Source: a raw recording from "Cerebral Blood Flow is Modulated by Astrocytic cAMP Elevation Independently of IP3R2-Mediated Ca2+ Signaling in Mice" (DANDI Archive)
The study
Astrocytes wrap the brain's blood vessels. The authors ask whether raising astrocyte cAMP changes vessel diameter, and whether this needs calcium release through the IP3 receptor type 2. In test mice, astrocytes carry bPAC, a bacterial enzyme that makes cAMP under blue light.

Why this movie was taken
It is one of many recordings and belongs to the control group for the bPAC mice, used to judge what the blue light does by itself. The mouse is an awake 11-week-old C57BL/6j female. Somatosensory cortex is seen from above with a one-photon macroscope. Astrocytes express Pink Flamindo, which brightens as cAMP rises; vessels are dark and single cells are not resolved. Left: fluorescence. Right: smoothed brightness change from the first 18 s (mid-grey none, white brighter, black dimmer; -12% to +12%). The excerpt runs 0 to 119.2 s, 150 frames 0.8 s apart, each averaging 4 raw frames. Blue light is on from 18.9 to 19.9 s; the even flash then is light leaking into the camera. Blood volume, movement and bleaching also alter brightness; motion and bleaching are uncorrected. Scale is not recorded.

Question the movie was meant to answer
In a control mouse, does brightness over tissue or vessels change after the blue-light pulse, and if so where and when?

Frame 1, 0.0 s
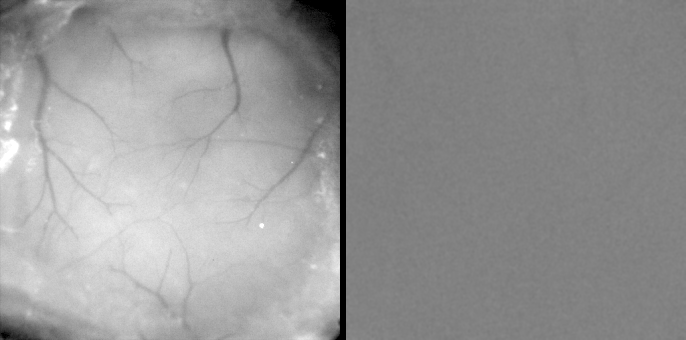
Astrocytes fill this somatosensory cortex, and their endfeet wrap its vessels, placing them between neurons and the blood supply. Noradrenaline and other signals acting on Gs-coupled receptors raise astrocyte cAMP, and the study asks whether such a rise alters vessel diameter. Pink Flamindo reports cAMP here as a pooled glow from many astrocytes, mostly superficial. Over it, pial vessels branch into finer twigs and appear dark because haemoglobin absorbs light and blood lacks the sensor. A vessel that widens, or tissue that takes on more blood, would therefore dim the signal without any fall in cAMP.

In bPAC mice, blue light would drive cAMP synthesis inside astrocytes. This control presumably lacks that enzyme, so the coming pulse tests what light alone, or the awake animal's own arousal, does to astrocytes and vessels.

For now the cortex is at rest: the change map is almost uniformly mid-grey, so astrocyte cAMP and blood volume lie near their 18 s average across the tissue. Only a faint darker line follows the large vessel at the upper edge of the window, probably a slight difference in its calibre or position, as an awake brain shifts and its vessels fluctuate spontaneously.

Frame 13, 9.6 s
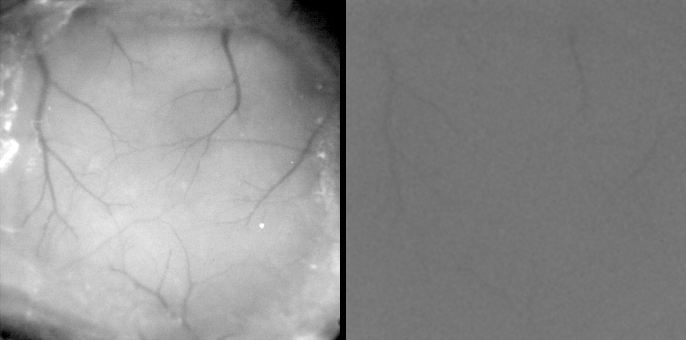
The cortex probably takes on a little more blood twice in this interval, at 7.2 and 9.6 s, well before the blue light. In between, and from 1.6 to 6.4 s, tissue brightness only flickers within about half a percent of baseline and no vessel stands out. In each dip the whole field dims within one frame, by about 0.6% at 7.2 s and 1% at 9.6 s, and the large pial vessels, including some of their branches, dim a further 0.2 to 0.5%.

Because several separate vessels darken together, without an obvious bright edge alongside, dilation fits better than a sideways shift of the brain. In other awake mice, whisking or brief arousal relaxes arteriolar smooth muscle within a second or two; something similar may be happening here, though behaviour is not shown, and the first dip is gone one frame later, which is quick for dilation. A small change in focus could also deepen vessel contrast, and a lamp fluctuation could dim the field.

The dimming is therefore poor evidence for falling astrocyte cAMP. It does show that vessel signals can shift without the pulse.

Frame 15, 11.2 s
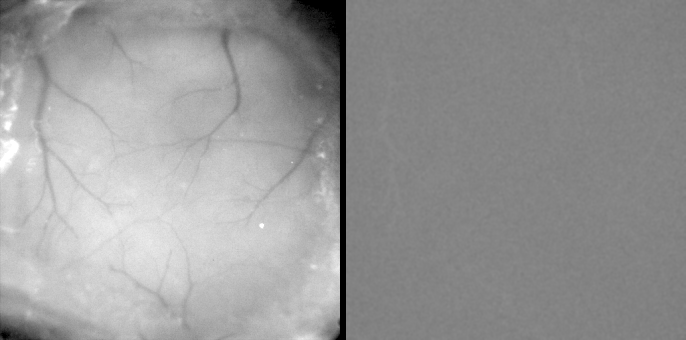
The cortex loses the extra darkness within one frame: by 10.4 s tissue and vessels are back near baseline, and at 11.2 s the tissue sits about half a percent above it, with the large pial vessels faintly brighter still. If blood volume is the cause, the vessels have gone from slightly fuller to slightly emptier than average.

That speed weakens my earlier preference for dilation. In other awake mice, arterioles usually take a few seconds to regain tone, and blood drains from veins more slowly still. A brief brain movement that altered focus, or breathing and heartbeat pulsations sampled unevenly at this frame rate, now seems at least as likely, while lamp flicker could add the uniform part.

Astrocyte cAMP is an unlikely cause, because its clearance generally takes many seconds and would not single out vessels. With the pulse still almost 8 s away, swings of about 1% in either direction belong to this mouse's unstimulated background.

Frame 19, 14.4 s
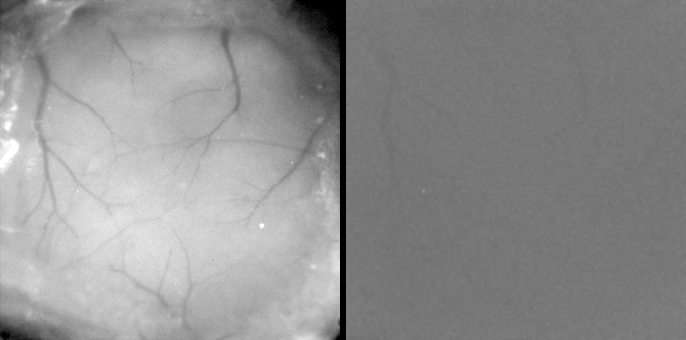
The large pial vessels probably hold slightly more blood again, still more than 4 s before the blue light. The big trunk at the left margin turns faintly darker than its surroundings by 12.0 s and stays so through 13.6 s, while the tissue remains close to baseline. At 14.4 s the vessel lines deepen, a second trunk joins, and the whole field falls to roughly 1% below baseline.

The vessel signal persists for over 2 s, which suits a small, slow rise in calibre or blood volume better than the one-frame swing at 9.6 s did, although a slight sustained shift in focus could look the same. The abrupt uniform part may be lamp or movement noise, so it need not share that cause.

Nothing here suggests an astrocyte cAMP rise: Pink Flamindo would brighten, and the single tiny bright speck at 14.4 s is too isolated and sudden to count. The dimming recurs at the size seen before, reinforcing about 1% as spontaneous background.

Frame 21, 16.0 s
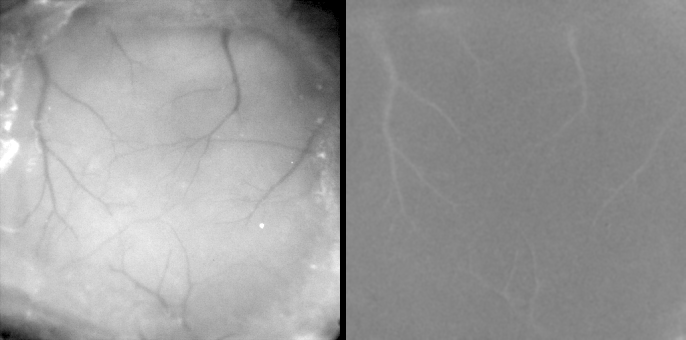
The large pial trunks suddenly absorb less light, about 3 s before the blue pulse, so light cannot be the trigger. The left-hand trunk starts to brighten by 15.2 s, and at 16.0 s the large trees follow, by roughly 1% relative to the tissue beside them, or about a sixth of a trunk's usual darkness; tissue is less than 1% above baseline.

The mouse probably moved, because the vessels slip sideways by a small fraction of their width while the window rim hardly moves. Blurring would only spread a vessel's darkness, whereas here the darkness summed across the left and upper trunks falls by 10 to 17% and small bright specks stay sharp. The trunks therefore probably hold less blood, or better-oxygenated blood. Two long thin vessels, one crossing mid-cortex and one oblique in lower cortex, hardly join in, so the trunks are probably veins. In other awake mice, large draining veins lose haemoglobin at the start of locomotion, before arteries fill [PMC11931294]; behaviour is not shown here.

A cAMP rise in endfeet is unlikely at this speed. My 1% estimate of spontaneous background was too low for vessels, and the quick reversal weakens the slow blood-volume rise I proposed at 14.4 s.

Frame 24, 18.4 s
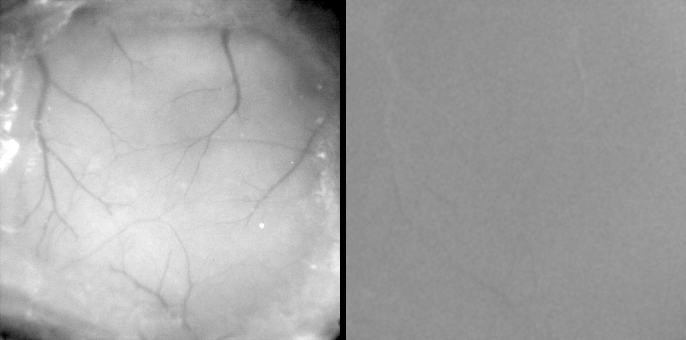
The large pial vessels regain their usual absorption before the scheduled pulse, ending an excursion of about 2 s. They remain bright at 16.8 s. By 17.6 s the right-hand and lower trees have almost faded, while the left and upper trunks still stand out. At 18.4 s only faint traces remain, and the lower branches of the left trunk and the nearby vein-like branch of the lower tree have turned slightly dark.

This uneven recovery suggests that the vessels refill at different rates, some of them briefly overshooting their resting blood content before any light arrives. In other awake mice, even small body movements dilate cortical arteries within a few seconds [PMC8802326], so blood pushed on by a movement at about 15 s could already be reaching these veins; behaviour is not shown.

Between 17.6 and 18.4 s the whole field also rises by about 1%, tissue and vessels alike. Astrocyte cAMP would rarely rise so evenly within one frame. Lamp variation is possible, as is the start of the blue-light leak if this averaged frame overlaps 18.9 s, so this rise is a poor measure of pre-pulse tissue.

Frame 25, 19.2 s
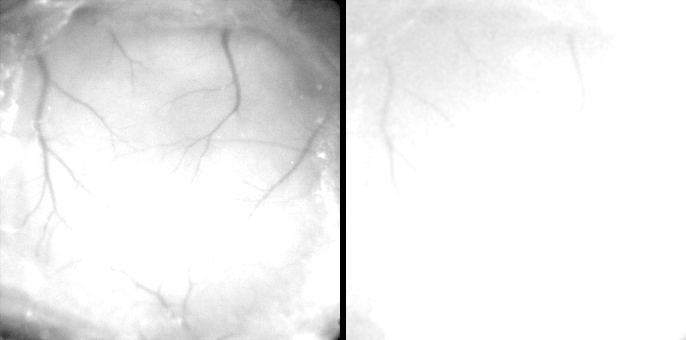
The cortex is now lit by the blue pulse, and nothing astrocytes or vessels do can be read through it. Nearly the whole change map jumps past its +12% limit within one frame, which matches the known light leak. An astrocyte cAMP rise would need receptor activation, synthesis and sensor binding, and would usually build over seconds.

The flash is less even than expected: it is strongest over central and lower cortex and weakest toward the upper left, where the pial trunks brighten less than the tissue around them. A uniform leak would raise dark vessels proportionally more, so part of the added light has probably passed through tissue, as scattered blue light or blue-excited fluorescence, and been absorbed by haemoglobin. The darker vessel lines therefore need not mean dilation.

The 18.4 s rise lacked this uneven pattern, making early leak a less likely explanation for it.

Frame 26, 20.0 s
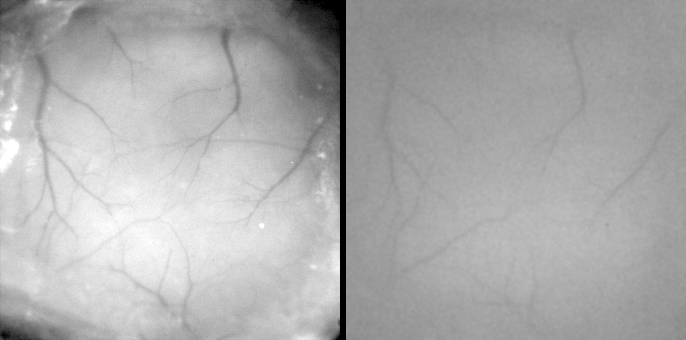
The cortex comes out of the pulse with no clear astrocyte or vascular response yet. Tissue falls from beyond the +12% limit to roughly 3 to 5% above baseline, highest over the central and lower cortex and lowest toward the top. That gradient repeats the flash, so the remainder is probably its tail, if this averaged frame still catches some blue light. Three other awake control recordings given the same 1 s pulse hold a similar remainder, nearly 6%, at this moment, and one given a 0.2 s pulse holds none, which fits a tail. In cultured cells blue light alone raised Pink Flamindo little [PMC5544736], so a direct effect on the sensor is less likely. Early cAMP synthesis cannot be excluded, but it should persist or build over the next seconds rather than follow the lamp's pattern.

The pial vessels, including a thin oblique one in the lower cortex, rise up to about 1% less than the tissue around them. Dilation could do this, but vessels also brightened less during the flash, and vessel changes nearly this large came before it. Whether the dark lines persist or deepen once the tissue glow fades will be the better test.

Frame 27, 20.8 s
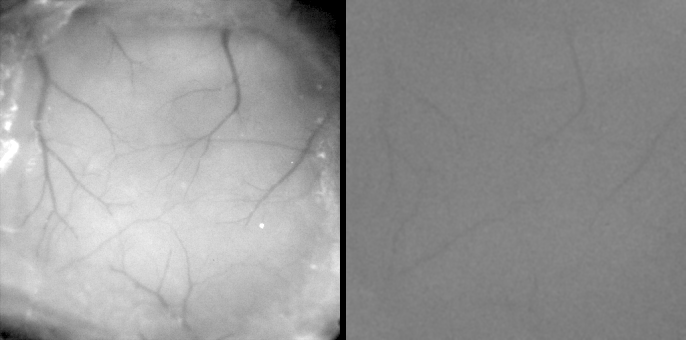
The astrocytes show no lasting cAMP signal from the pulse so far: the extra tissue brightness collapses within one frame to within about half a percent of baseline, and its central-to-lower gradient almost disappears. In a bPAC mouse recorded the same way, tissue is still about 11% bright at this point, so a large cAMP rise would be easy to see. This supports the leak tail; a slower rise could still follow.

The pial vessels partly pass the test I set. Dark lines of 0.3 to 0.5% outlast the glow along the upper and right-hand trunks, parts of the left tree and the thin oblique vessel, so the flash pattern cannot explain them; the lower tree has largely faded. The oblique vessel loses about as much light as the trunks although it is normally only about a quarter as dark, so sharper focus cannot explain it, and slight dilation is likely there. The movement suspected at about 15 s could be the cause, since movement dilates cortical arteries within seconds [PMC8802326]. Blue light itself can also relax arteriolar smooth muscle in naive mice [PMC5290324]. Their timing overlaps, so a light-evoked response is unproven.

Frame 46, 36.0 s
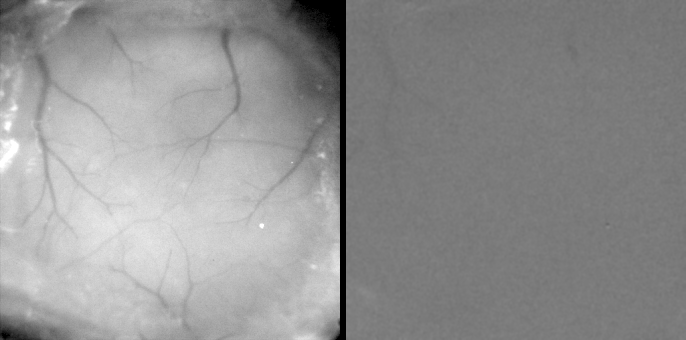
Two thin pial vessels, probably arteries, seem to dilate briefly, while the astrocytes show no sustained cAMP rise in the 16 s after the pulse. The oblique vessel stays dark through 22.4 s and has nearly faded by 23.2 s. A second thin vessel, crossing mid-cortex, is darkest at 21.6 to 23.2 s, by 0.2 to 0.3%, and is near baseline after 24.8 s. Meanwhile the left trunk and the vein-like branch of the lower tree turn bright, by about 0.4% from 22.4 to 25.6 s, as veins would if fresher, oxygen-rich blood washed through them. Opposite signs in neighbouring vessels rule out focus or lamp changes as the sole cause. The pulse and the movement suspected at about 15 s remain rival triggers. A second awake recording of this mouse favours the movement or chance, because its vessels brighten rather than darken at this stage after the same pulse.

The dilation does not last. From 28.0 s the left trunk alternates between faintly dark and neutral, within its pre-pulse range.

Tissue Pink Flamindo stays within about half a percent of baseline and ends slightly below it at 36.0 s, through bleaching, a little more blood or lamp noise. A bPAC mouse stays about 9% bright at this stage; a rise too small to overcome these fluctuations cannot be excluded.

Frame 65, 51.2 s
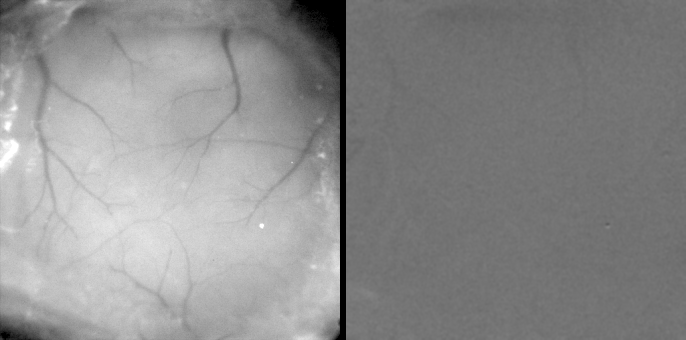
The astrocytes still show no cAMP rise, now more than 30 s after the pulse. Tissue brightness recovers to about baseline at 38.4 s, then sinks unevenly to roughly 1% below it by 51.2 s, whereas rising cAMP would brighten Pink Flamindo. The dimming is broad and slow, so gradual bleaching of the sensor is a likely contributor. Bleaching should not reverse, however, so the recovery at 38.4 s means that lamp noise or blood volume also matters. A band along the upper edge, near the large vessel there, darkens a little more from 46.4 s, perhaps because blood volume rises locally or the brain shifts slightly.

The pial vessels show no sustained dilation or constriction. Lower branches of the left trunk turn faintly bright at 40.8 s and fade by 43.2 s. At 51.2 s the trunk is faintly dark higher up and faintly bright lower down, a mixed pattern that suits small brain movement better than one calibre change along the vessel.

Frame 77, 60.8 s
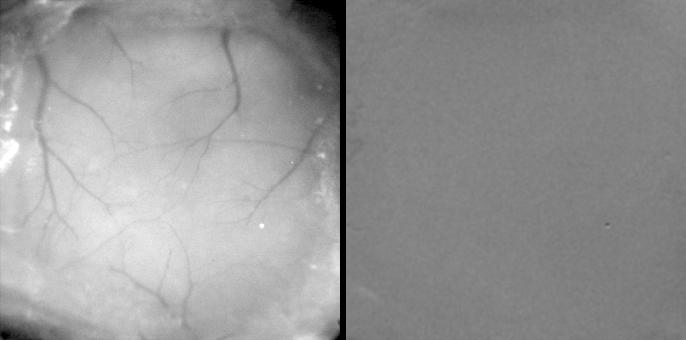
The astrocytes still give no sign of a cAMP rise 41 s after the pulse. Tissue stays about half to 1% below baseline through 59.2 s, with small flickers, then returns to baseline or just above it by 60.8 s. So abrupt and broad a recovery suits lamp variation, or perhaps a quick blood-volume change, better than cAMP synthesis. Bleaching cannot recover like this, so I gave it too much weight at 51.2 s; any bleaching so far is smaller than these swings.

The pial vessels show only brief, inconsistent changes. The left trunk is faintly bright at 52.8 s and faintly dark at 56.0 s, when a branch of the lower tree is faintly bright instead; all have faded by 60.8 s. Opposite signs in separate trees suggest slight tilting of the brain or independent spontaneous tone, not a shared light response.

The darker band along the upper edge persists through the recovery, so it is a local effect, probably a slow positional shift or slightly more blood there.

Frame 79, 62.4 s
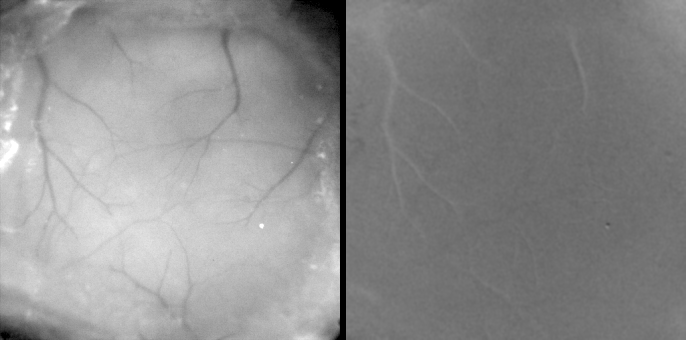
The brain moves briefly, probably because the awake mouse does, and its large pial vessels begin to lose blood or fill with better-oxygenated blood. At 61.6 s the vessels are still nearly flat. By 62.4 s the left trunk and its branches and the upper trunk are about half to 1% brighter than the tissue around them, with weaker lines in the lower tree and little along the right-hand vessel. The upper trunk carries a dark edge beside its bright line, the mark of a small sideways shift, but the broad brightening of the left tree has no such partner and needs a real fall in absorption.

Meanwhile, tissue in the central cortex sinks to about 1.5% below baseline and the window's margins stay brighter. A little more blood within the tissue, movement or a lamp dip could each do this. Falling astrocyte cAMP is a poor fit for so quick a change.

The episode resembles the one at 16.0 s, before the pulse, so this is unlikely to be a delayed light response. The darker band along the upper edge reverses at the same moment, which a slow positional shift would not do; it probably follows blood in the large vessel there.

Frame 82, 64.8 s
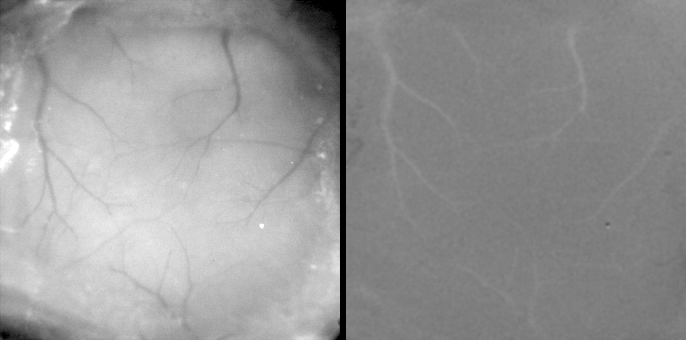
The pial trunks probably carry less blood, or better-oxygenated blood, for a few seconds, while the tissue recovers. After the left and upper trunks, the right-hand vessel and lower tree brighten at 63.2 s, and all peak at 64.0 s, at roughly 1% above the tissue, with finer branches joining. By 64.8 s most lines are weaker, and the tissue has climbed from 1.5% below baseline to about baseline.

Defocus does not explain this: it would spread the vessels' darkness without reducing it and would dull small bright specks, yet the darkness summed across the left and upper trunks falls by about 15 to 19% and the specks stay sharp. The thin oblique vessel does not brighten, and the thin mid-cortical one scarcely does, so the loss spares the probable arteries. Passive emptying of veins during movement fits this better than arteriolar constriction. The left trunk leading the right-hand vessel by about one frame suggests that the veins do not empty simultaneously.

Astrocyte cAMP shows no separate rise, because tissue Pink Flamindo merely regains baseline. The similar pre-pulse episode at 16.0 s still favours spontaneous activity over a light response.

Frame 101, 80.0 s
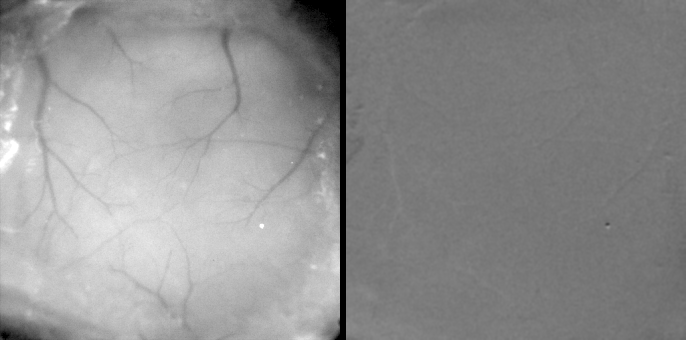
The pial vessels regain their usual absorption by 66.4 s, and then some overshoot it: at 66.4 to 68.8 s the thin oblique vessel is 0.2 to 0.3% darker than its surroundings, with the right-hand trunk also faintly dark. This probable dilation comes about 3 to 4 s after the venous episode and without any light, so the similar darkening at 20.8 s did not need the pulse, although the mid-cortical vessel does not repeat it.

Another episode follows. The left trunk brightens from 68.8 s, every large tree stands out by up to about 1% at 72.0 to 72.8 s, and by 75.2 s the trunk has turned faintly dark. A brief fall in venous blood, or a rise in its oxygenation, again fits. The spacing of about 8 s would also suit slow vasomotion, but two episodes cannot establish a rhythm.

From about 77 s the lower left trunk and the vein-like branch of the lower tree stay faintly bright, as they did at 22 to 26 s, so a regional change in drainage or oxygenation may recur there; no lasting calibre change follows the light. Astrocytes show no cAMP rise 60 s after the pulse: tissue Pink Flamindo drifts to nearly 1% below baseline, consistent with bleaching, lamp variation or slightly more blood.

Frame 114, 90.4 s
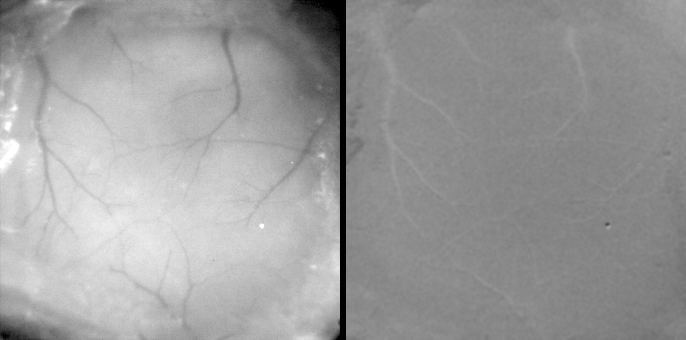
The pial veins probably empty, or fill with better-oxygenated blood, twice more without a lasting calibre change. All the trees are nearly flat at 81.6 s, bright from 83.2 s with a peak near 1% at 84.0 s, and flat or slightly dark by 86.4 to 87.2 s. A second episode starts in the left trunk at 88.8 s and peaks there and in the upper trunk at 89.6 s, with the right-hand vessel weaker. At 88.8 s the upper trunk carries a dark edge beside its bright line, so the brain also shifts sideways, probably because the mouse moves. That shift is too small to produce the broad line along the left trunk, where summed darkness falls by about a seventh.

The second episode comes only about 6 s after the first, which weakens the regular vasomotion I considered at 80.0 s; irregular bouts of movement fit better, though behaviour is not shown.

Tissue Pink Flamindo rises from about 1% below baseline to slightly above it, mostly between 88.8 and 90.4 s. So quick and broad a rise suits lamp variation, movement or less blood better than astrocyte cAMP; whether it persists will test that.

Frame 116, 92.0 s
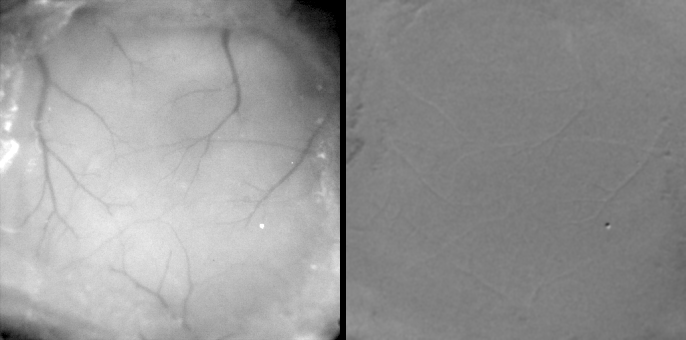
The large pial vessels refill as this episode ends, with no lasting change in calibre. The broad bright signal along the left trunk largely collapses by 91.2 s and weakens along the upper trunk, while the right-hand vessel and the oblique lower part of the upper trunk become clearer. By 92.0 s these two carry thin bright and dark edges side by side, as expected when a dark vessel is displaced slightly across the tissue. Simple constriction would brighten a vessel without a dark partner. The window rim is displaced in the same direction, so this offset probably belongs to the head or the microscope rather than to the brain inside the skull.

The episode therefore combines two things: a brief fall in trunk absorption, which reverses, and a small displacement, which remains. The left tree again led the right-hand one, as at 62 to 64 s, which suits veins that empty and refill in turn.

Tissue Pink Flamindo sinks back to about baseline or just below, so the rise at 90.4 s fails the persistence test. Astrocyte cAMP would rarely clear that fast; lamp variation or movement remains likelier.

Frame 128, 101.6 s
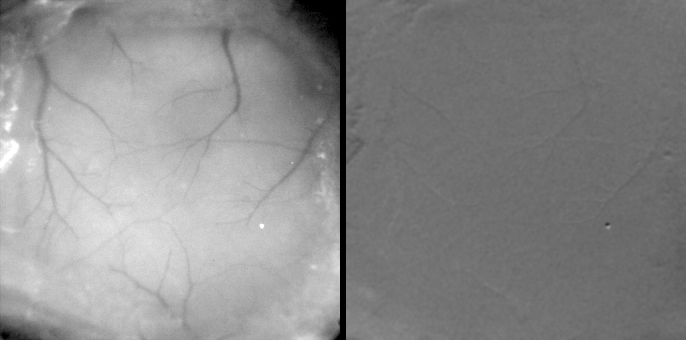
The pial vessels overshoot slightly and settle, with no lasting change in calibre. At 94.4 s all the large trunks are faintly dark, by 0.3 to 0.6%, about 5 s after the last bright episode, as expected if the veins refill past their resting content. The left trunk and the vein-like branch of the lower tree are then faintly bright from about 97 to 99 s, while the upper trunk is not, and nearly flat by 101.6 s. This pair brightened together at 77 to 82 s too, so regional drainage or oxygenation may vary there.

The right-hand vessel and the oblique part of the upper trunk keep their thin paired bright and dark edges for nearly 10 s. A bright speck near the right-hand vessel's lower end also carries a dark-bright pair; since it is not a vessel, narrowing cannot explain it. The window rim is offset as well, so the head or microscope has probably drifted, rather than the brain within the skull.

Astrocytes show no cAMP rise about 80 s after the pulse. Tissue Pink Flamindo slips unevenly to 1 to 1.5% below baseline, partly recovering at 99 to 100 s. Bleaching may contribute to the decline, but the reversal needs lamp variation, movement or blood volume as well.

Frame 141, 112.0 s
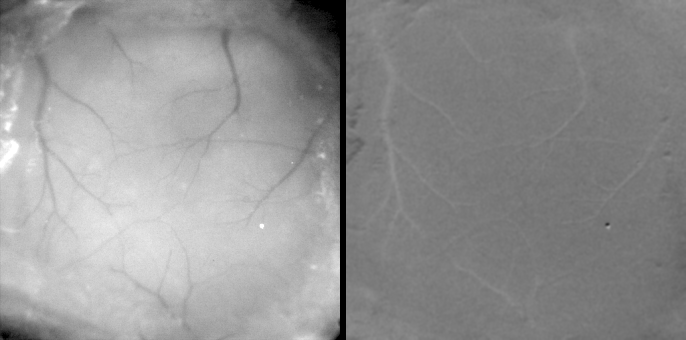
The large pial vessels go through two more brief bright episodes, peaking at 106.4 and 112.0 s at roughly 1% above the tissue on the left trunk, probably because their blood content falls, or its oxygenation rises, when the awake mouse moves. The first has faded by 108.8 s, when lower branches of the left trunk turn faintly dark. It involves all the large trees and lingers in the upper parts of the left and upper trunks, whereas the second favours the left trunk, down to its lower branches, and the lower tree.

This changing pattern suggests that different veins empty to different degrees. The broad bright lines lack a dark partner and again remove more than a tenth of the left trunk's summed darkness, so neither a sideways shift nor defocus explains them. Arteriolar constriction fits less well, because the thin oblique and mid-cortical vessels change little.

The bright speck keeps its paired edges throughout, so the slow offset persists beneath these episodes.

Tissue Pink Flamindo falls to about 2% below baseline by 110.4 s, then recovers roughly 1.5% as the vessels brighten at 112.0 s. So quick a rebound is not persuasive evidence of astrocyte cAMP, more than 90 s after the pulse; less blood could lift both.

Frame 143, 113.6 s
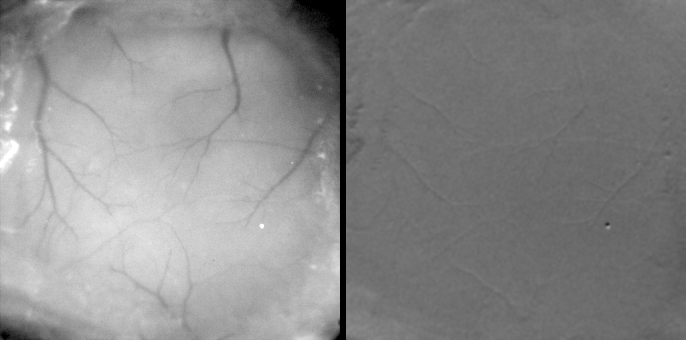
The pial vessels regain their usual absorption without a lasting calibre change, leaving only the small offset the recording has held since about 92 s. The broad bright line along the left trunk fades to half within one frame, by 112.8 s, and is gone by 113.6 s, when its oblique branch, the oblique part of the upper trunk and the lower tree carry thin bright edges, partly paired with dark ones.

The long trunks running from the upper margin toward the lower tree stay nearly flat. A shift mainly along their length would explain this, because it displaces oblique vessels across the tissue but slides such trunks along themselves. The bright speck's dark-bright pair fits the same direction, and so does the window rim, so the head or microscope has probably drifted. The trunks' brief brightening therefore needed something else, most likely a fall in their blood content or a rise in its oxygenation.

Tissue Pink Flamindo falls by about 1%, to 1.7% below baseline, so the rebound at 112.0 s did not last. Lamp variation or returning blood, perhaps on top of bleaching, fits better than changing astrocyte cAMP.

